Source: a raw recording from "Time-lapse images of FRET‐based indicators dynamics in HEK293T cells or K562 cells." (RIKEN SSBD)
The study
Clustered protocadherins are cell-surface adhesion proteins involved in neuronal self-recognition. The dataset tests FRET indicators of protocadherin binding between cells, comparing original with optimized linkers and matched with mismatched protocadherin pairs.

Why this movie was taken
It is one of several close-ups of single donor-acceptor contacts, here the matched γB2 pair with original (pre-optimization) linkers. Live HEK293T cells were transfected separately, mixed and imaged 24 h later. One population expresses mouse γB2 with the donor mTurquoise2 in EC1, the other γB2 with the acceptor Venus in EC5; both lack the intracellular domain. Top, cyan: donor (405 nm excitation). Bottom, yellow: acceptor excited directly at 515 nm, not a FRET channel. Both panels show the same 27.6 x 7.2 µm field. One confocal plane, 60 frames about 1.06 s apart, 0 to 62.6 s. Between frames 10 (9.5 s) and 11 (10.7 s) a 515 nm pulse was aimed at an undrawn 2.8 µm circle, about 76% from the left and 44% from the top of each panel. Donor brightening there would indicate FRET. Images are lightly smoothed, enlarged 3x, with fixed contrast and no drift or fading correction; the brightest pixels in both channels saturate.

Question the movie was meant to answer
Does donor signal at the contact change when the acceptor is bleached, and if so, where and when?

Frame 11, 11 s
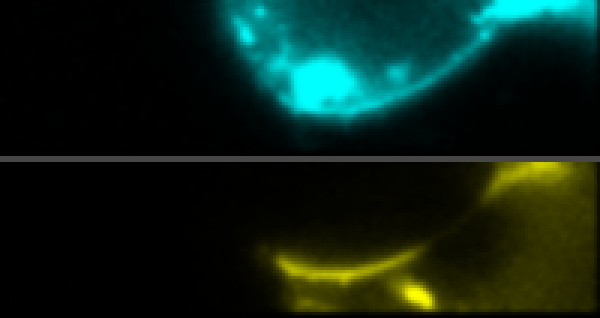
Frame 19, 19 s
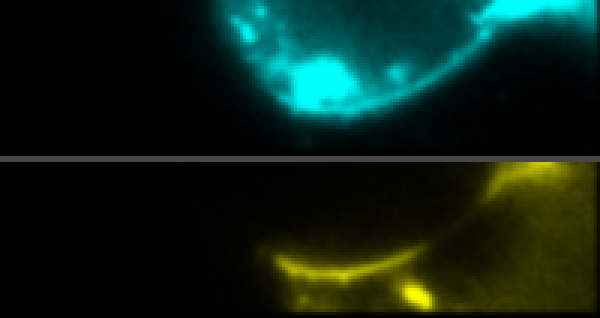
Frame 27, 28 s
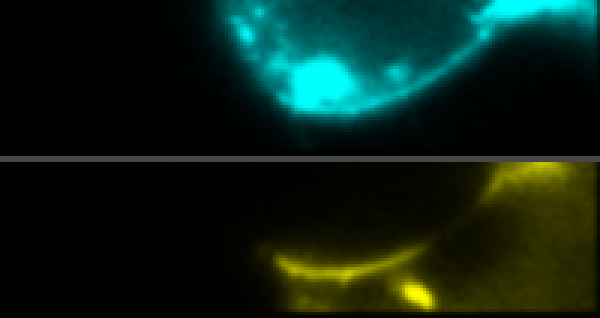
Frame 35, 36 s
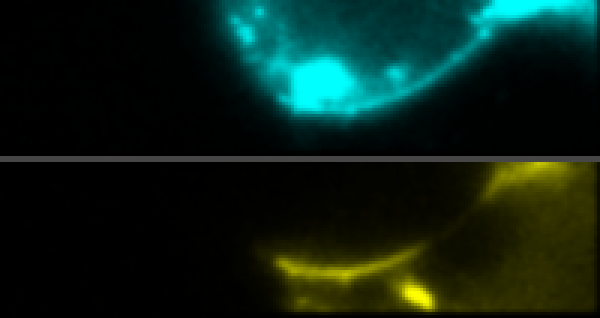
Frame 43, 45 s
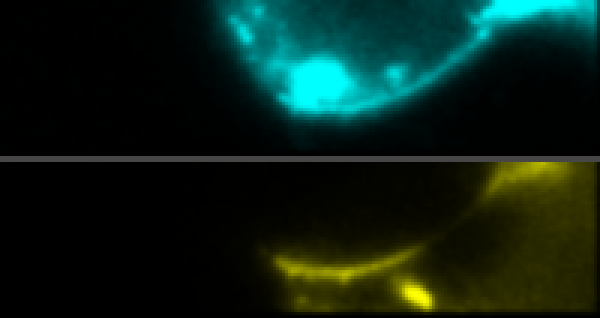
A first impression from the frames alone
Donor in the bleached gap does not fade while donor next door does, the reverse of the simple FRET expectation. The notes measure a steady donor gain in the gap to 63 s, while donor on the unbleached arc slips about 5%. Unquenched donors stay excited longer and should photobleach at least as fast as quenched ones. Meanwhile the unbleached bands lose 30-40% of Venus, which should slowly unquench donors there and raise them by a few percent. So the gap should fade and the neighbour should hold up; the opposite is reported. Inference: the reference arc may be contaminated by the halo of the shrinking donor mass or by drift, or fresh donor may enter the gap, or the small gain may not be purely FRET. This tests the main conclusion from within the movie.

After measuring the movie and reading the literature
Odd donor dimming beside bleach is probably local
In one movie the donor line beside the bleached spot dims by about 5% while the spot holds steady, but that line lies against a bright shrinking mass and none of five sister movies shows the pattern in the same main measure, so it is probably a poor reference region rather than evidence against FRET; the cause is not proven.

Tests that could not be run come first. No raw unsaturated data, donor-only movie, z-stack or arc far from the bright mass is available, so the cause of the dimming is untested. One test partly went against my reading: on the outer half of the line, away from the mass, the contrast weakens but does not vanish.

What is seen: once the moving membrane is tracked, donor in the bleached gap is steady (+0.6%, 95% -0.4 to +1.8) and the neighbouring line falls (-4.6%, -6.1 to -3.0), in 6 of 7 neighbour bins. Tracking by Venus gives the same answer. In-plane drift therefore does not create the contrast, although it dominates any fixed region: fixed bands fade about 15% in both places. The first reader's numbers are broadly right.

Their meaning is weaker. Donor inside the same cell does not fade (51.9 to 52.7), so there is no visible photobleaching for the paradox to act on, although that is not the membrane pool. The loss does not follow the bleach border: the left half of the gap is -1.2%, the right half +2.1%, the border bin 0.0%. The arc is a poor reference: light inside it is nearly as bright as the line, the adjacent mass shrinks, and an injected 3% line rise would move its trend by only 0.5%. Against this, inner-light loss and peak loss correlate weakly (r = 0.32), and some bins fade without inner loss.

The pattern repeats in 0 of 5 sister movies on the tracked peak. Two clearly show the reverse, two are undecided, and one has no usable gap. The neighbour rises in 3 of 5, as dequenching predicts, but one movie shows no rise despite 16% Venus loss, and another rises less than its own bleached spot predicts. In one undecided movie the outer-half measure does show the original sign.

Single-plane, smoothed, saturating images could have contributed: smoothing spreads light from the mass, saturation hides changes in it, and tilt or focus change cannot be checked. Frame averaging did not create the contrast, which appears as a trend over 50 frames.

The gap gain is consistent with FRET: it follows Venus loss in space, and bleached Venus cytosol adds little donor signal. Photoactivation of cyan protein is untested here, though the paper reports no FRET in mismatched pairs.

The nearest paper opened, PMC8593154, measures the bleached circle; no neighbour control was found in the passages read. PMC2571114 already asks for registration and donor-fade correction. What remains is one local, unreplicated contrast, most likely from its reference region (about 0.65); real local donor loss stays possible (about 0.25).

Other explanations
1) Real local loss or redistribution of donor protein from the arc, about 0.25: survives tracking by either channel and the outer-half test; fitted line falls 42 to 26 units at x about 124-130 (degenerate). One movie only.
2) Focus or membrane tilt differing along the contact, counted within the main explanation: outer light rises on both arc and gap; no z data, untestable.
3) Donor photobleaching faster on the quenched arc, below 0.05: interior donor is flat, though that is not the membrane pool.
4) Pure in-plane drift: rejected as the whole account; the contrast survives tracking.
5) Gap gain mainly a Venus photoproduct, about 0.05: bleached acceptor cytosol loses 21 Venus units and the donor channel gains 0.27, scaling to under 2 units at the gap against an 8-14 unit gain.
6) Photoactivation of the cyan protein by 515 nm light: reported for CFP and Cerulean; untested here for mTurquoise2, no donor-only movie. The paper reports no FRET in mismatched pairs.
7) Fresh donor entering the gap: not separable; right half gains 2%.

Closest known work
Nearest: PMC8593154 (opened), the same experiment; it plots the bleached spot, not the neighbour contrast. PMC2571114 (opened in passages): acceptor-bleach FRET needs registration, donor-fade, photoproduct and partial-bleach correction; a few pixels' shift alters its efficiency; same class of error, different sample. PMC3072413 (passages): cyan proteins brighten 10-15% under YFP-exciting light; a rival for the gap gain, not the arc loss. PMC5607329 (passages): FRET itself changes photobleaching rates, the principle behind the reader's expectation. PMC6338835, PMC6023872 (abstracts only): acceptors slow donor switching or bleaching. Left as new: only a local, unreplicated contrast.

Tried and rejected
Fixed-mask bands (dominated by drift). A ±2.5 px search that clipped larger drift and gave a false -40% in the gap of 190220_01 pre (corrected). Line/step/tail fit (degenerate on the arc). First outer-half estimate (arc mean -0.5±2.0%), replaced by the pooled one (-1.8%). Interior donor in another movie as fade reference: two regions gave -9% and +24% as organelles moved. My first choice of 'clean' sister bands was made after seeing them and is replaced by the uniform rule, whose exclusions (7 to 8 bins in three movies) still matter.

